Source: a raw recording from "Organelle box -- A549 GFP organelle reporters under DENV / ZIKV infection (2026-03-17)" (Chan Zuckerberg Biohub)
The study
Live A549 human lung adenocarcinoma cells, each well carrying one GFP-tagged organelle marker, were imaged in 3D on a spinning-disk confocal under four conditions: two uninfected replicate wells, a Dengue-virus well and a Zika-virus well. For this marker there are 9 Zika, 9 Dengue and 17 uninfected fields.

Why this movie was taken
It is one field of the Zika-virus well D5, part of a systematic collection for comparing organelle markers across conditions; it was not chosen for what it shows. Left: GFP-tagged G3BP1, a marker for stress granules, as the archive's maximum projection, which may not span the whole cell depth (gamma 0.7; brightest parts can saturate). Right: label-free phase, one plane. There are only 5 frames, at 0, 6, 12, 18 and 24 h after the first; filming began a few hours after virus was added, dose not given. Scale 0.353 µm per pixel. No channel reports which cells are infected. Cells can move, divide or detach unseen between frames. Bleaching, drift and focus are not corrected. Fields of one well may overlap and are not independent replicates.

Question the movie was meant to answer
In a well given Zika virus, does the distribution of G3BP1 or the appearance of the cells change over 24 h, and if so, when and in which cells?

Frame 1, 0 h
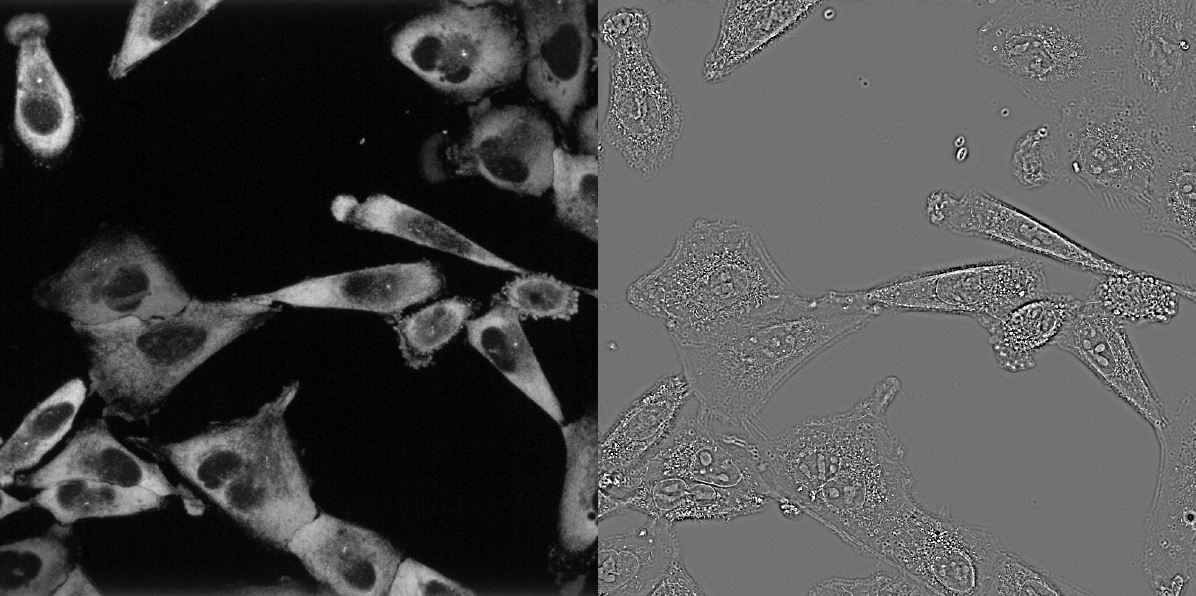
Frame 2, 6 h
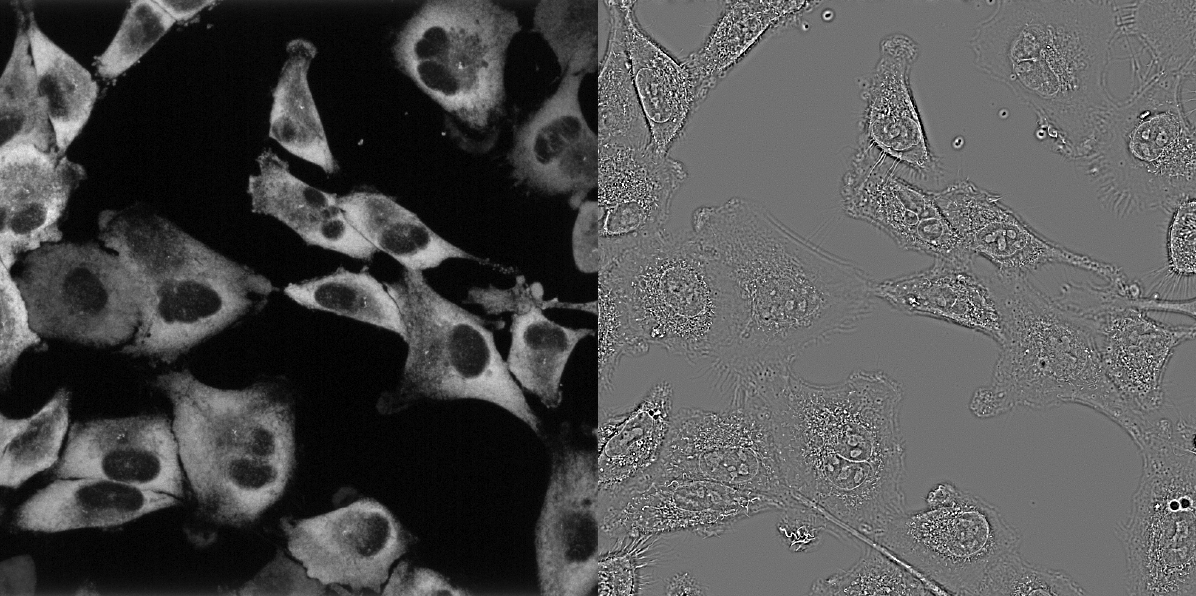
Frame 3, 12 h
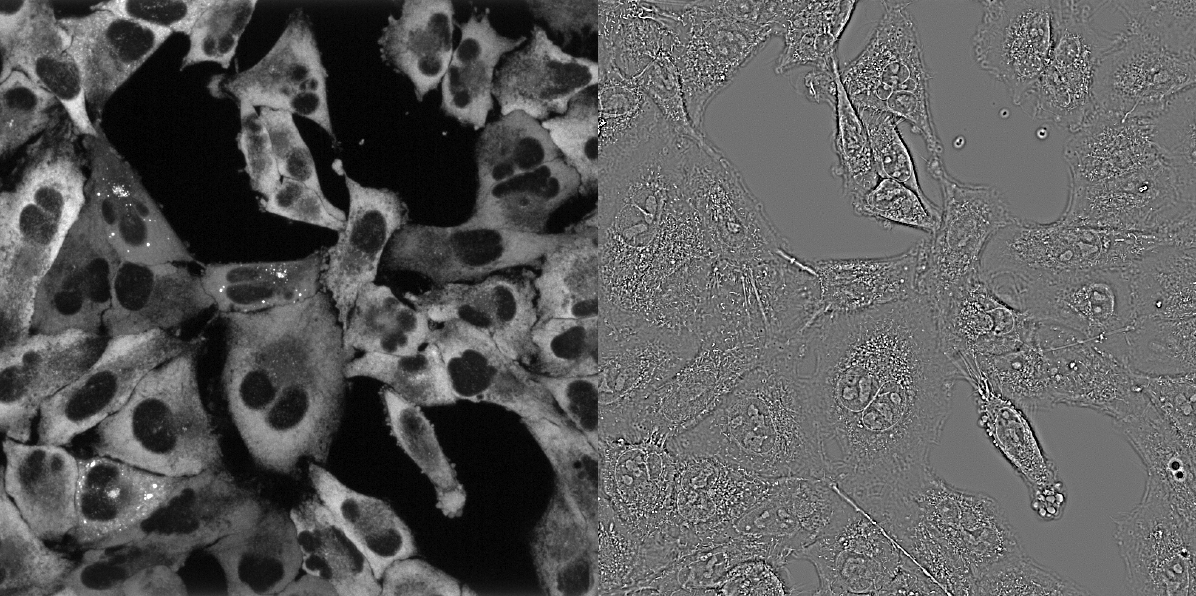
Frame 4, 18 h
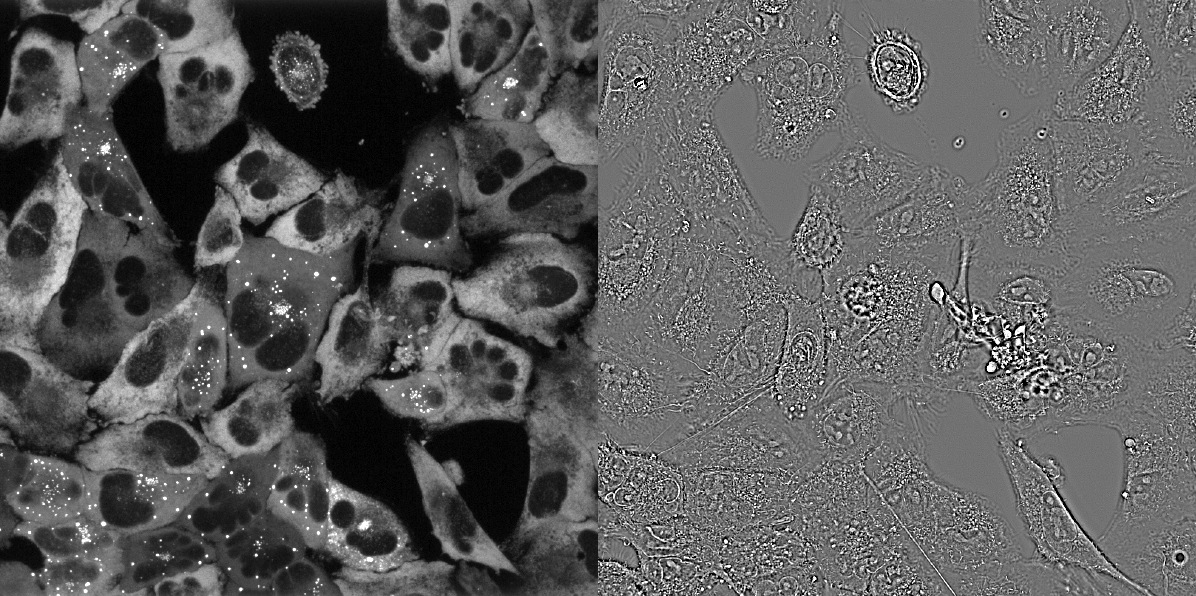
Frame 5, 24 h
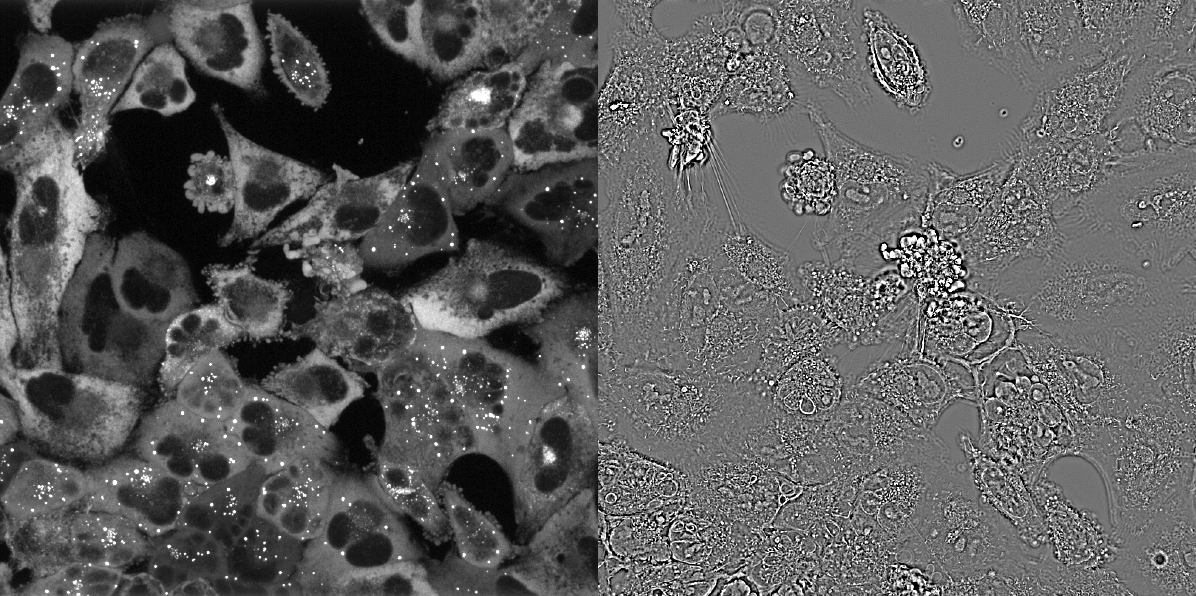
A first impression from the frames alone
Granules favour cells with dim, smooth G3BP1 cytoplasm, not the brightest expressers. Many granule-bearing cells have a dim, even cytoplasm, while several adjacent bright cells with mottled cytoplasm stay diffuse, often across a sharp cell border. The first two clear responders already looked dim and smooth at 12 h. Strong G3BP1 expression is known to favour condensation, so a simple overexpression artefact predicts the opposite. Lower expression, greater flatness or a changed cytoplasm could mark responding cells. The smooth texture might reflect reorganised organelles. Exceptions exist: a few bright, grainy cells hold irregular masses, and one dim pair stays clear.

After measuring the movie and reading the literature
Cells with G3BP1 dots tend to look dimmer
In three fields of one well given Zika virus, cells with stress-granule-like dots usually showed weaker diffuse G3BP1 fluorescence than dot-free cells in the same field, but the overlap was wide, a smoother texture was not a reliable difference, and neither cell thickness nor whether dimness came first could be tested.

What could not be tested comes first. The film has no infection label, no thickness measure and 6 h gaps, so it cannot show whether dim cells truly hold less G3BP1 or whether dimness precedes the dots. The texture claim was tested and failed beyond the main field.

Bright G3BP1 dots appear from 12 h. Strict spot counts reach 187, 125 and 54 at 24 h in three Zika-well fields, against 6 and 0 in two uninfected fields. The response goes with the virus well; which cells are infected is unknown.

The dimness holds as a tendency. At 18 h, 39 dotted cells carried about 0.67 of the diffuse signal typical of clear cells in their field (55 cells; P=0.745, none of 5,000 permutations as extreme). All three fields agree in direction, only one is individually significant. Dotted cells were 15 of 24 in the dimmest quartiles and 2 of 24 in the brightest. The cells share one well and were scored unblinded, so the p-value flatters. A segmentation-free comparison showed no dimness at 18-24 h; it was contaminated by texture, but it does not support the claim.

Smoothness is not a general feature. The main field shows it at 24 h; the pooled test is null (p=0.49) and one field runs the other way.

Nor is dimness shown to come first. Six of eight provisional responders lay below the clear-cell median beforehand, but the groups do not differ (0.225 v 0.277, p=0.44). Five of eight dimmed as dots appeared and three did not (p=0.28). Similarly dim, smooth cells without dots are seen in uninfected fields, and one dim pair in the main movie stays clear.

Could the data handling produce this? Partly. A projection of unknown depth can make flat cells look dim, and flat cells might respond more; this cannot be excluded. Downsizing and video coding may blur texture, gamma-coded bright dots saturate, and non-blind selection may add bias. Poor visibility of dots in bright cells is unlikely: added dots were recovered in at least 36 of 40 trials.

My inference is a mixture of cell-to-cell variation and some signal loss. Field medians fall in all three Zika fields, but also in the Dengue field, which has few dots, and slightly in one uninfected field.

The nearest paper opened, PMC10830107, finds granules in 10% of Zika-infected A549 cells, nearly all p-eIF2alpha positive. PMC6613768 reports modestly lower G3BP1 in infected Huh7 cells. What remains new is only the per-cell association, in one well. Deciding it needs z-stack concentration, a volume marker, an infection marker and finer time steps.

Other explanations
1. Consequence only (movement into dots, less synthesis, degradation): about 0.25. For and against as above; 5 of 8 onset tracks fall.
2. Predisposition only (lower expression makes dots likelier): about 0.10. For: 6 of 8 onset cells below the clear median beforehand. Against: p=0.44; dim cells without dots. The tracks mix fields and time points.
3. Thickness or spreading alone: about 0.15. A projection of unknown depth cannot exclude that flat cells look dimmer and are also infected or respond more readily. No measurement here counts against it.
4. Scoring or visibility artefact alone: about 0.05. Against: added spots recovered in at least 36 of 40 trials at every brightness. Non-blind scoring remains.
Separate questions: overexpression as the cause of the dots is disfavoured for most cells by the dimness and by rare dots in uninfected wells, not for the few bright cells with irregular masses. The dots could be RNase L-dependent bodies (PMC7008361) rather than canonical stress granules; untested.

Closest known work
Nearest, PMC10830107 (opened, passages only): A549 infected with Zika; 10% of infected cells contain stress granules at 24 h, nearly all p-eIF2alpha positive. Same: virus, cell line, marker, minority response. Differs: fixed cells; diffuse G3BP1 in granular v clear cells not reported in passages read. 
PMC6613768 (opened, passages only): Zika-infected Huh7; about 10% of infected cells with TIA-1 granules; modest G3BP1 decrease by blot, although its abstract says abundance is unchanged for stress granule proteins. Differs: bulk, other cell line. 
PMC7008361 (opened, passages only): RNase L-dependent G3BP1 bodies in A549 after poly(I:C). Differs: no Zika in passages read. 
PMC8177694 (opened, passages only): RNase L, dengue and cell-to-cell differences in A549; not diffuse G3BP1. 
PMC11234502 (not opened; abstract): review. 
Left as new: only the per-cell association of granules with lower projected diffuse G3BP1 in living cells of one Zika well.

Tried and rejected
Automatic nuclear rings: took gaps for nuclei and accepted texture as spots; discarded. Segmentation-free annuli: no dimness around Zika spots at 18-24 h (P 0.45-0.54) and texture P below 0.5, i.e. rougher around spots; contaminated by texture and perinuclear clusters but reported as not supporting. Hand patches: partly on cell borders; same direction for brightness, weaker. Patch tracks: some misplaced, replaced by polygons, where the onset-clear difference shrank from x0.77 v x1.09 to x0.94 v x1.08. T2 identity is doubtful. Patch positions were revised after viewing overlays, a further source of bias. Phase was viewed only. Remaining Zika, Dengue and uninfected fields were not opened.

